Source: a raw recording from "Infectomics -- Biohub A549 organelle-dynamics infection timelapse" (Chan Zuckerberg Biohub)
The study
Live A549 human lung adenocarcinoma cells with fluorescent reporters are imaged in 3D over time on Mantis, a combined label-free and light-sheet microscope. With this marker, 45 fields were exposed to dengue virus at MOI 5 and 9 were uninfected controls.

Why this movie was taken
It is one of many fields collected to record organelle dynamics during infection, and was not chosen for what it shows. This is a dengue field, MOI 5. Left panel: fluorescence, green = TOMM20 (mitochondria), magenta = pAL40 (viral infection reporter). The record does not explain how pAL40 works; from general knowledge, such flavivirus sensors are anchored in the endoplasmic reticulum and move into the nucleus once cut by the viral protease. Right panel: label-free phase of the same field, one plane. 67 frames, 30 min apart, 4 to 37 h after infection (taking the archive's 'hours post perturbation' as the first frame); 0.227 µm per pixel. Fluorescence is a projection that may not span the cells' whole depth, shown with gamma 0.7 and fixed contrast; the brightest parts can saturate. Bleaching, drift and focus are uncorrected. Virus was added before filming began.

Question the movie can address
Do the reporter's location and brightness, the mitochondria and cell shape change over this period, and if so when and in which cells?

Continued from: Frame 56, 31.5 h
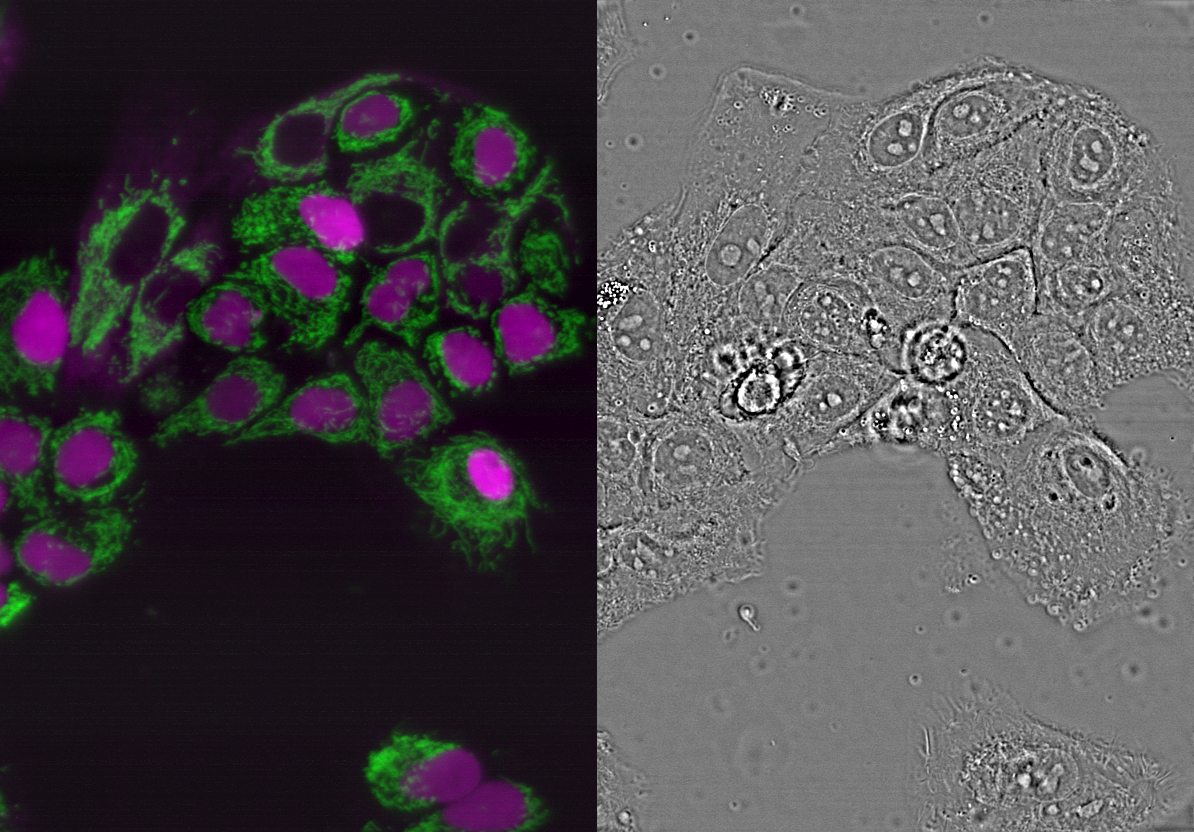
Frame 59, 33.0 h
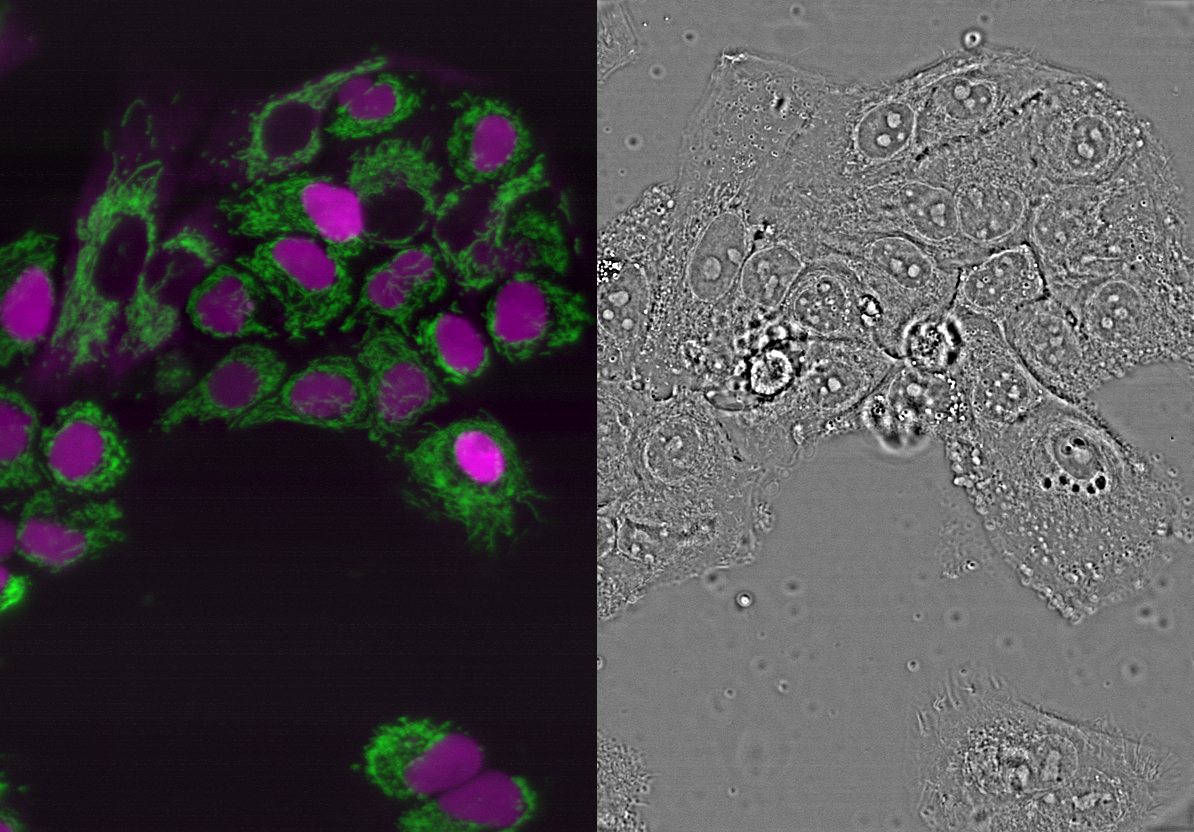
The island is in a steadier phase: no cell divides or newly fragments, and reporter release does not visibly spread. Nuclei no longer keep a fixed rank, however. The vesicle-rich cell and one interior cell stay bright, whereas the two lower island nuclei that led at 19.5 h have faded to about a third of that level, with mitochondrial threads across them. Loss of this size, while other nuclei hold, suggests reporter turnover or fading protease activity, although covering and depth contribute. The dark nuclei stay dark, still consistent with uneven infection, protease activity or reporter expression.

One apoptotic remnant has shifted aside, partly revealing a nucleus with a distinct nucleolus beneath it; that cell keeps its TOMM20 threads and nuclear pAL40. The remnant therefore probably rests on a living neighbour, favouring extrusion over engulfment.

In the vesicle-rich cell, compact dense bodies become more numerous, from a few to a row beside the nucleus with others at or over it. They are probably small vacuoles, since this cell has vacuolated before, though lipid droplets could look similar. Its thread-like mitochondria and near-saturated nucleus persist.

Mitochondria increasingly cross a notched island nucleus and cap one side of a reporter-dark one, suggesting transport or a depth shift, without general fragmentation.

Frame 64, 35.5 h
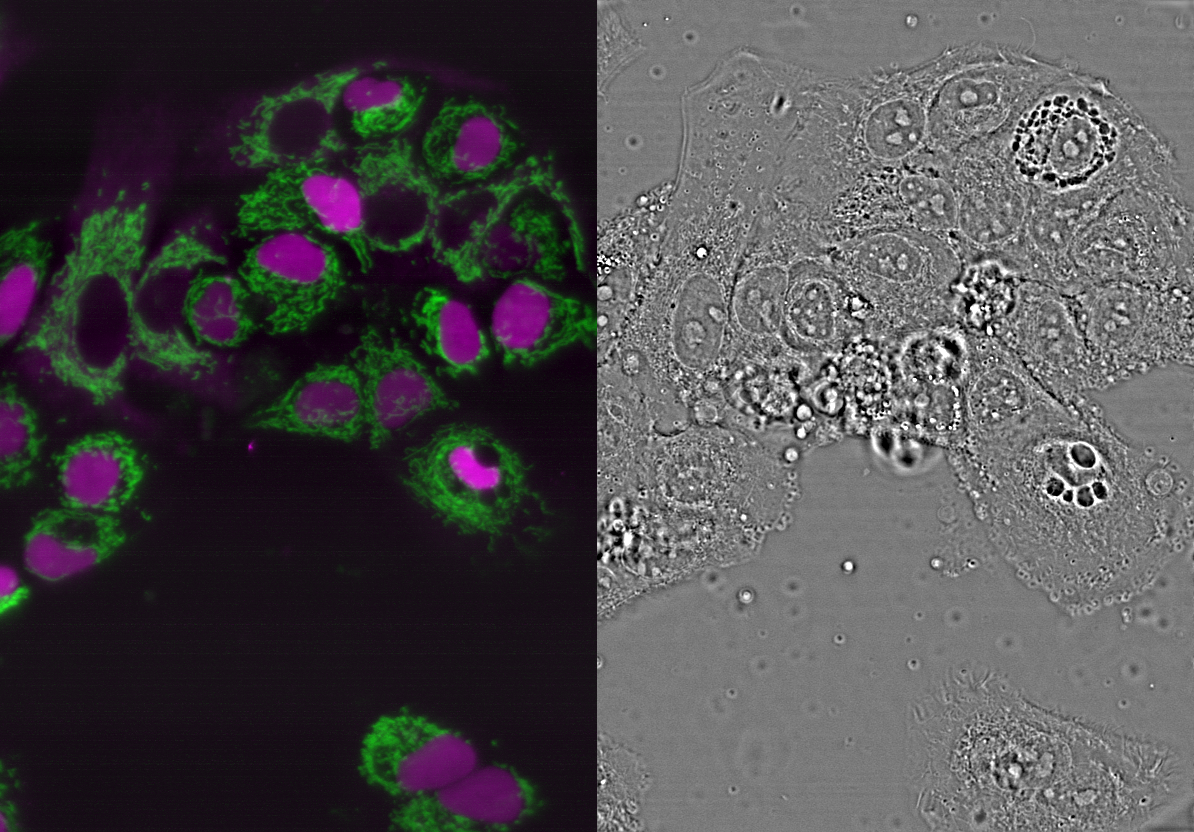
Death and vacuolation now advance together. Two more island cells, the notched one and a lower-left neighbour of earlier remnants, hold thread-like mitochondria through 34.0 h. By 34.5 h the notched cell has fragmented and the other is shrinking; by 35.0 h it too is a cluster of bodies, and by 35.5 h almost no TOMM20 or pAL40 remains in either. This again fits apoptosis. Both had modest nuclear pAL40 at death, though the notched nucleus had been clearly brighter around 22-24 h. Clustering near remnants suggests local death signals or shared infection, while the brightest reporter cells survive.

Vacuoles form in several living, reporter-positive cells. They ring the nucleus of an upper-right cell by 34.5 h and enlarge within an hour; smaller ones gather beside a bright island nucleus, and others appear in the left-hand group. In the vesicle-rich cell, the dense bodies swell, and from 34.0 h one indents or covers the nucleus, carving a notch in pAL40, which favours vacuoles over lipid droplets.

ER-derived vacuolation occurs in Zika-infected cells, but swollen endosomes or stress could explain this too. Mitochondria remain thread-like around these vacuoles. Neither reporter-dark cells here nor uninfected cells filmed alongside show comparable perinuclear rings, a suggestive link though still in few cells.

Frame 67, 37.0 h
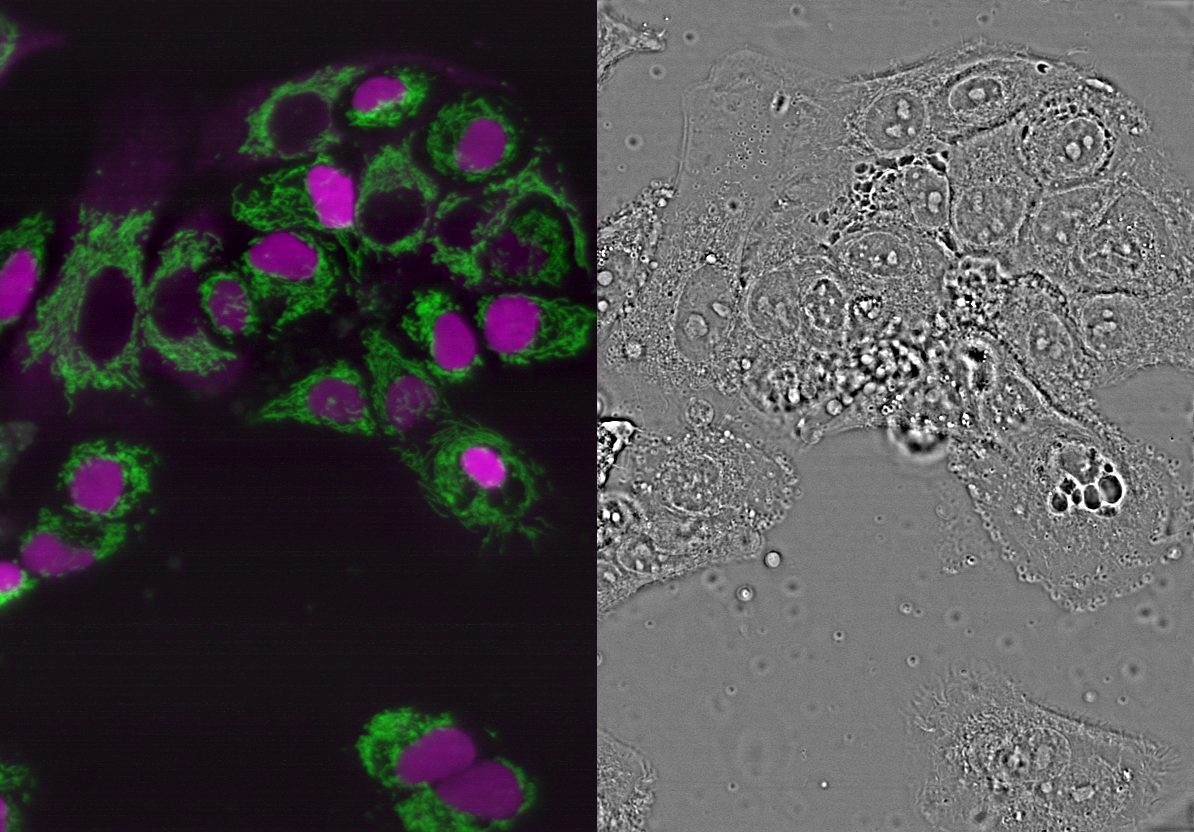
Vacuolation proves reversible again and moves between cells. The upper-right cell's perinuclear ring is full through 36.0 h, then largely shrinks by 36.5-37.0 h, while vacuoles enlarge beside the brightest island nucleus. Shrinkage within 30-60 minutes suggests fluid-filled compartments, perhaps swollen endosomes, and weakens irreversible ER vacuolation. In the vesicle-rich cell, the vacuole that notched the nucleus is gone or displaced by 36.0 h and pAL40 refills the notch, while the row along the nucleus's other side keeps swelling, so the notch was local displacement or covering rather than reporter loss. These cells keep nuclear pAL40 and thread-like mitochondria.

Another reporter-positive cell, at the left margin, is intact at 35.5 h but a blebbed remnant by 36.0 h, its nuclear signal gone, again fitting apoptosis.

Overall, nuclear pAL40 emerged unevenly, mainly from about 9 to 18 h, and several nuclei stayed dark to the end. Deaths came from 24.5 h onward, mostly clustered and sparing the brightest cells, without general mitochondrial fragmentation among survivors. Nuclei in uninfected fields never filled, so nuclear pAL40 most likely reports dengue protease. Late refractile bodies also multiplied in infected fields but not in uninfected ones, which links the deaths and vacuoles to infection at the population level; which dying cells were infected is not shown.

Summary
A549 cells form a cohesive island that keeps dividing, moving and repairing its junctions while exposed to dengue. If pAL40 works like similar sensors, NS2B-NS3 cleavage frees it from the ER to enter nuclei. At 4 h nuclei were mostly dark or faint. pAL40 was rising in three of four early sister nuclei by about 9.5 h, entered the undivided vesicle-rich nucleus from 11 h as its cytoplasmic haze fell, and marked many nuclei by 17.5 h, while others stayed dark. With a similar sensor in U2OS cells, nuclear entry began near 8 h and was half-complete near 14 h [PMC9640912]. Cells divided repeatedly until about 12.5 h, then sporadically through 28.5 h. Reporter-positive mothers lost nuclear signal at mitosis and their daughters regained it within about an hour, consistent with envelope breakdown and re-import. From 24.5 h, six cells of varied reporter level fragmented, probably by apoptosis. Fluid-filled vacuoles grew and shrank in survivors. TOMM20 networks shortened in mitosis and collapsed in death, but stayed largely thread-like elsewhere to 37 h.

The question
The movie answers most of it. pAL40 became nuclear in many cells: about 3 clearly positive nuclei at 9.5 h, 8 at 11.5 h, 13 at 13.5 h and 19 at 17.5 h, then no further spread. Three uninfected fields, all from one well, showed no such rise, so dengue protease is the likeliest cause. Individual brightness is less secure: nuclei moved through the imaged depth, and both markers changed together across fields near 18 and 27 h. Even so, the two leading island nuclei faded to about a quarter of their 19.5 h level by 34 h while an interior one rose, so reporter rank is not fixed. Mitochondria were displaced by vacuoles and nuclei without general fragmentation; TOMM20 dimmed about as much in uninfected fields. Dengue protease can cleave mitofusins and slow fusion in A549 cells [PMC4696832], which thread shape alone would not reveal. Cell shape changed through division, vacuolation and deaths (24.5-25, 28-30, 34.5-35 and 36 h). Late refractile bodies multiplied in infected fields from three wells but not in the uninfected ones.

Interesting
1. Reporter-positive cells divide and refill daughter nuclei (15.0-16.5, 22.0-23.0 and 28.0-29.0 h). Infected cells may still cycle and pass on cleaved reporter. The pattern is clear; that each such cell is infected is likely but unproven. A cleavage-resistant reporter, a chromatin marker and NS3 staining would test it.

2. Vacuoles beside nuclei grow and shrink, sometimes within 30-60 minutes (23.0-27.0, 27.0-31.0 and 34.5-37.0 h), in reporter-positive cells. They could be swollen endosomes or ER. Reversibility is well supported. Comparable rings were not seen in sampled uninfected frames, though single vacuoles were, so a viral cause is plausible. Dextran uptake, LAMP1 and ER markers would identify them.

3. Deaths cluster around earlier remnants, in cells whose reporter ranged from dim to fairly bright; the brightest survived. Dying neighbours may spread signals, or neighbours may share infection, but few cells and shifting brightness make this tentative. A caspase reporter, caspase inhibition and spatial statistics across infected and control fields would test clustering, and viral RNA staining would show whether the dying cells were infected.

